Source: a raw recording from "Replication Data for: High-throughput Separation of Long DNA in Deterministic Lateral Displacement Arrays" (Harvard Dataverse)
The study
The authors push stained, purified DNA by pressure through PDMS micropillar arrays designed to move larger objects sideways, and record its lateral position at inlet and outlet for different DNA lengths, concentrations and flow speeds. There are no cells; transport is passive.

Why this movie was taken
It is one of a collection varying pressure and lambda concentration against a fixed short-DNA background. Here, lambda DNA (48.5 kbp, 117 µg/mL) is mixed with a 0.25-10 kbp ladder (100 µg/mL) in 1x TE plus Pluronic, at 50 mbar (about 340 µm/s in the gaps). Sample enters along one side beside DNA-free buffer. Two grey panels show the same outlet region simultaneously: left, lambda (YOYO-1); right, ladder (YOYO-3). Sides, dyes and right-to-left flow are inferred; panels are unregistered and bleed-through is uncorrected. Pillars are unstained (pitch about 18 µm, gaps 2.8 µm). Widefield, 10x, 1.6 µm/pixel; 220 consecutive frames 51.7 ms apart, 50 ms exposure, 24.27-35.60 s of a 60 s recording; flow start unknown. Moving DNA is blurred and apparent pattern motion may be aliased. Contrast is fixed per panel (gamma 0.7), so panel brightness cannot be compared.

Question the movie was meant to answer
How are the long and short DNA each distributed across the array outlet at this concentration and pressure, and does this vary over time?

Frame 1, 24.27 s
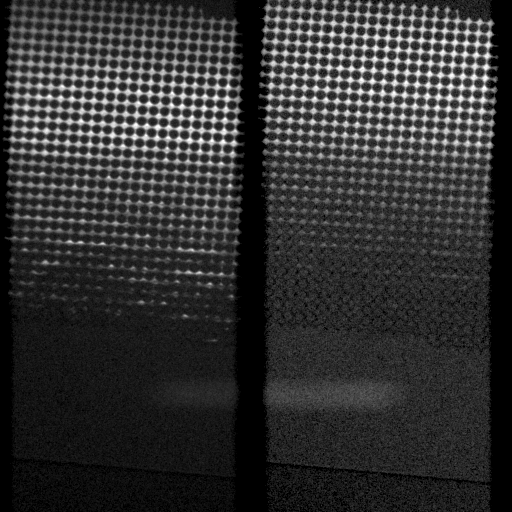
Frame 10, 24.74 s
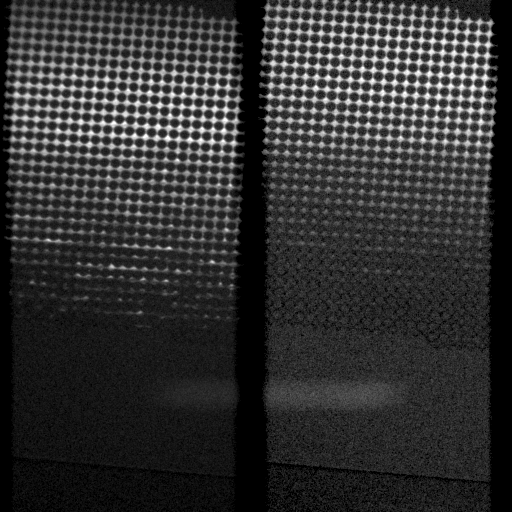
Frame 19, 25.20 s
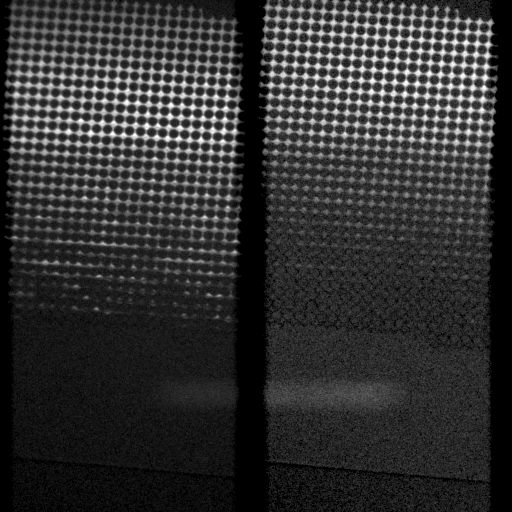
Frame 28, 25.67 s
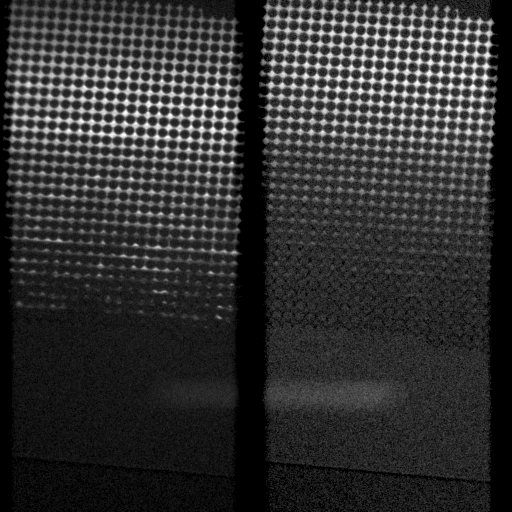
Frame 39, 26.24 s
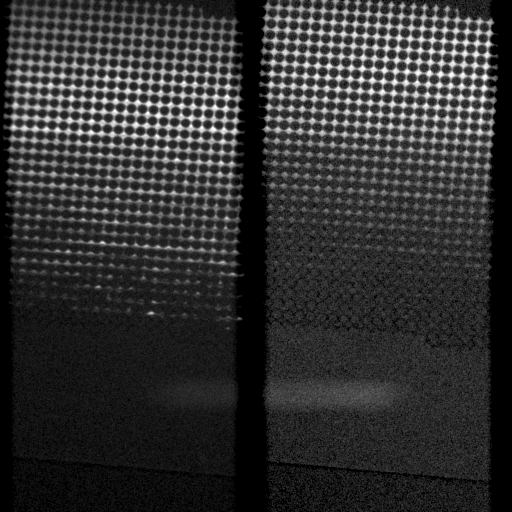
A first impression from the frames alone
Lambda and ladder panels appear to share the same two lateral edges, so part of the 'ladder' shoulder may be lambda signal. Seen: in both panels a bright band drops at about mid-array to a dimmer shoulder. That shoulder then fades near the row where the lambda streaks begin. Both edges stay put for the whole recording. The notes describe a broad overlap of ladder and lambda but do not point out that the edges coincide. Inference: two species sorted independently by size need not share edges. Bleed-through would copy lambda's outer edge into the ladder panel, and the notes put the coupled signal at about 10-20% in the fringe. The ladder may therefore end nearer mid-array, and the real overlap may be smaller than the panels suggest. The inner step could instead be the old sample-buffer interface, or short DNA carried along with lambda. The panels are unregistered, so the match is approximate.

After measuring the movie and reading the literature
Long-DNA light fakes the ladder's outermost tail
In this recording light that follows the long DNA accounts for most of the faint outer tail in the short-DNA picture, but the two streams do not end at the same place and roughly half to three quarters of the short-DNA shoulder remains after that light is subtracted.

The decisive control, a lambda-only or ladder-only recording, does not exist among the movies available, so the cause of what follows is untested. In a second high-lambda movie (230 ug/mL) the shoulder result below did not repeat.

Long (lambda) and short (ladder) DNA leave this sorting array in overlapping streams. The first reader proposed that both panels share two lateral edges and that part of the ladder shoulder is lambda light.

Once the panels are registered on the pillars, the edges do not coincide. Lambda falls to 50, 30 and 10% of its peak at y=175, 233 and 298, the ladder at 152, 176 and 235. Lambda reaches further in 220 of 220 frames, and by more than one row in 211 to 220, so averaging did not create the mismatch. Both profiles share a flatter stretch near y=185 and a steep fall near y=250-280, probably what was seen.

Some ladder-panel light does follow lambda. In the fringe the coefficient is about 0.18, positive in 11 of 11 time blocks, but 0.166-0.202 depending on the filter. A time shift abolishes it. At y=212-259 the structured correlation is 0.98-0.99; farther out that statistic is unreliable.

Subtracting 0.14-0.20 removes 55% to all of the ladder signal beyond y=252. At y=150-200 it keeps 66-77%, at y=200-230 52-69%. The most severe version, using each row's own coefficient, keeps 57-58% and 48-51%, with 4-5 of 7 shoulder rows above half. So in this movie the outer tail is largely false and about half or more of the shoulder is not a lambda copy.

Other movies give mixed support. The 10 mbar movie, where lambda forms its own band, shows a faint duplicate in the ladder panel. At 230 ug/mL coupling is strong, and subtraction leaves only 13-37% of the shoulder: there bleed-through may dominate, or real co-movement inflates the coefficient. Coupling is weak at 100 mbar, and the 1000 mbar value breaks my rough gain scaling. After subtraction the ladder here is 3-5 rows broader than in the 10 and 100 mbar low-lambda movies, but the 230 ug/mL ladder is not broader than the 10 mbar one. I therefore do not claim a concentration trend.

The nearest paper is the source itself (PMC9611613): it reports similar trajectories, short-DNA broadening and possible carrying by lambda. I found no bleed-through correction in its main text; the supplement was unavailable. Optical bleed-through and dye transfer are indistinguishable here; slow YOYO-1 equilibration (PMC3799460) mildly favours optics. What remains new is a correction to one profile, not a phenomenon.

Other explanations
1. Shoulder mainly bleed-through, ladder really ending near mid-array (about 15%). For: local kappa up to 0.27 leaves only about half; the 230 ug/mL movie keeps 13-37%. Against: 4-7 of 7 shoulder rows keep over half here; kappa 0.25 drives the outer rows negative when an offset of 0.003-0.006 is allowed; the 10 mbar ladder also reaches past mid-array.
2. YOYO-3 moved onto lambda as the main source of the coupled light rather than optics (about 20%; concerns cause, compatible with the best explanation). For: same signature. Against: YOYO-1 equilibration is very slow without heat or salt (PMC3799460); not tested for YOYO-3. The kappa/bar ratio overlaps in main and 230 ug/mL (0.06-0.12 and 0.11-0.14) but is scattered at 100 mbar (0.02-0.14) and fails at 1000 mbar (about 0.7-1.1), so it decides little.
3. Short DNA carried by lambda in the fringe (about 15% as a notable contributor). For: proposed by the paper; kappa rises inward. Against: at y212-259 no structure beyond a lambda copy is needed. A constant ladder:lambda ratio would mimic bleed-through and cannot be excluded.
4. Common pillar lattice or illumination making common edges (about 5%). Against: edges differ by rows in 211-220 of 220 frames and coupling vanishes at shifted time.

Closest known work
PMC9611613 (opened; nearest): same experiment, reports the overlap and short-DNA broadening. Left as new: only a coupling estimate and a corrected profile for this one movie. PMC3799460 (opened, passages): slow YOYO-1 equilibration; no arrays, no YOYO-3. PMC10603618, PMC10893274 (openings only): DNA waves in pillar arrays, different question. PMC8234192 (opening only): YOYO-1 intercalation modes.

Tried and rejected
Unregistered panel averages: drift and gamma bias them. Max-min contrast: noise inflates faint rows. Static bump slope 0.35 in main and 0.73 at 230 ug/mL: far above the moving-body coefficient, contains shared real structure; it goes against a low kappa if all bumps were lambda, but 0.35 would drive every row beyond y=246 negative at offset 0.006. Ghost-bar gain reference: unvalidated, fails at 1000 mbar. Structured correlations above 1 or with non-positive noise estimates: discarded. In the 10 mbar movie the moving-body kappa has covariance near or below zero and is unusable.
PROCESSING: time averaging cannot create the edge mismatch, since it is present in 220 of 220 single frames; gamma and segment choice do not change the order. Fixed contrast, clipping (about 0.05%), smoothing and a non-zero display offset could shift kappa and retention. The excerpt is 11 s of 60 s, so later behaviour is unknown.

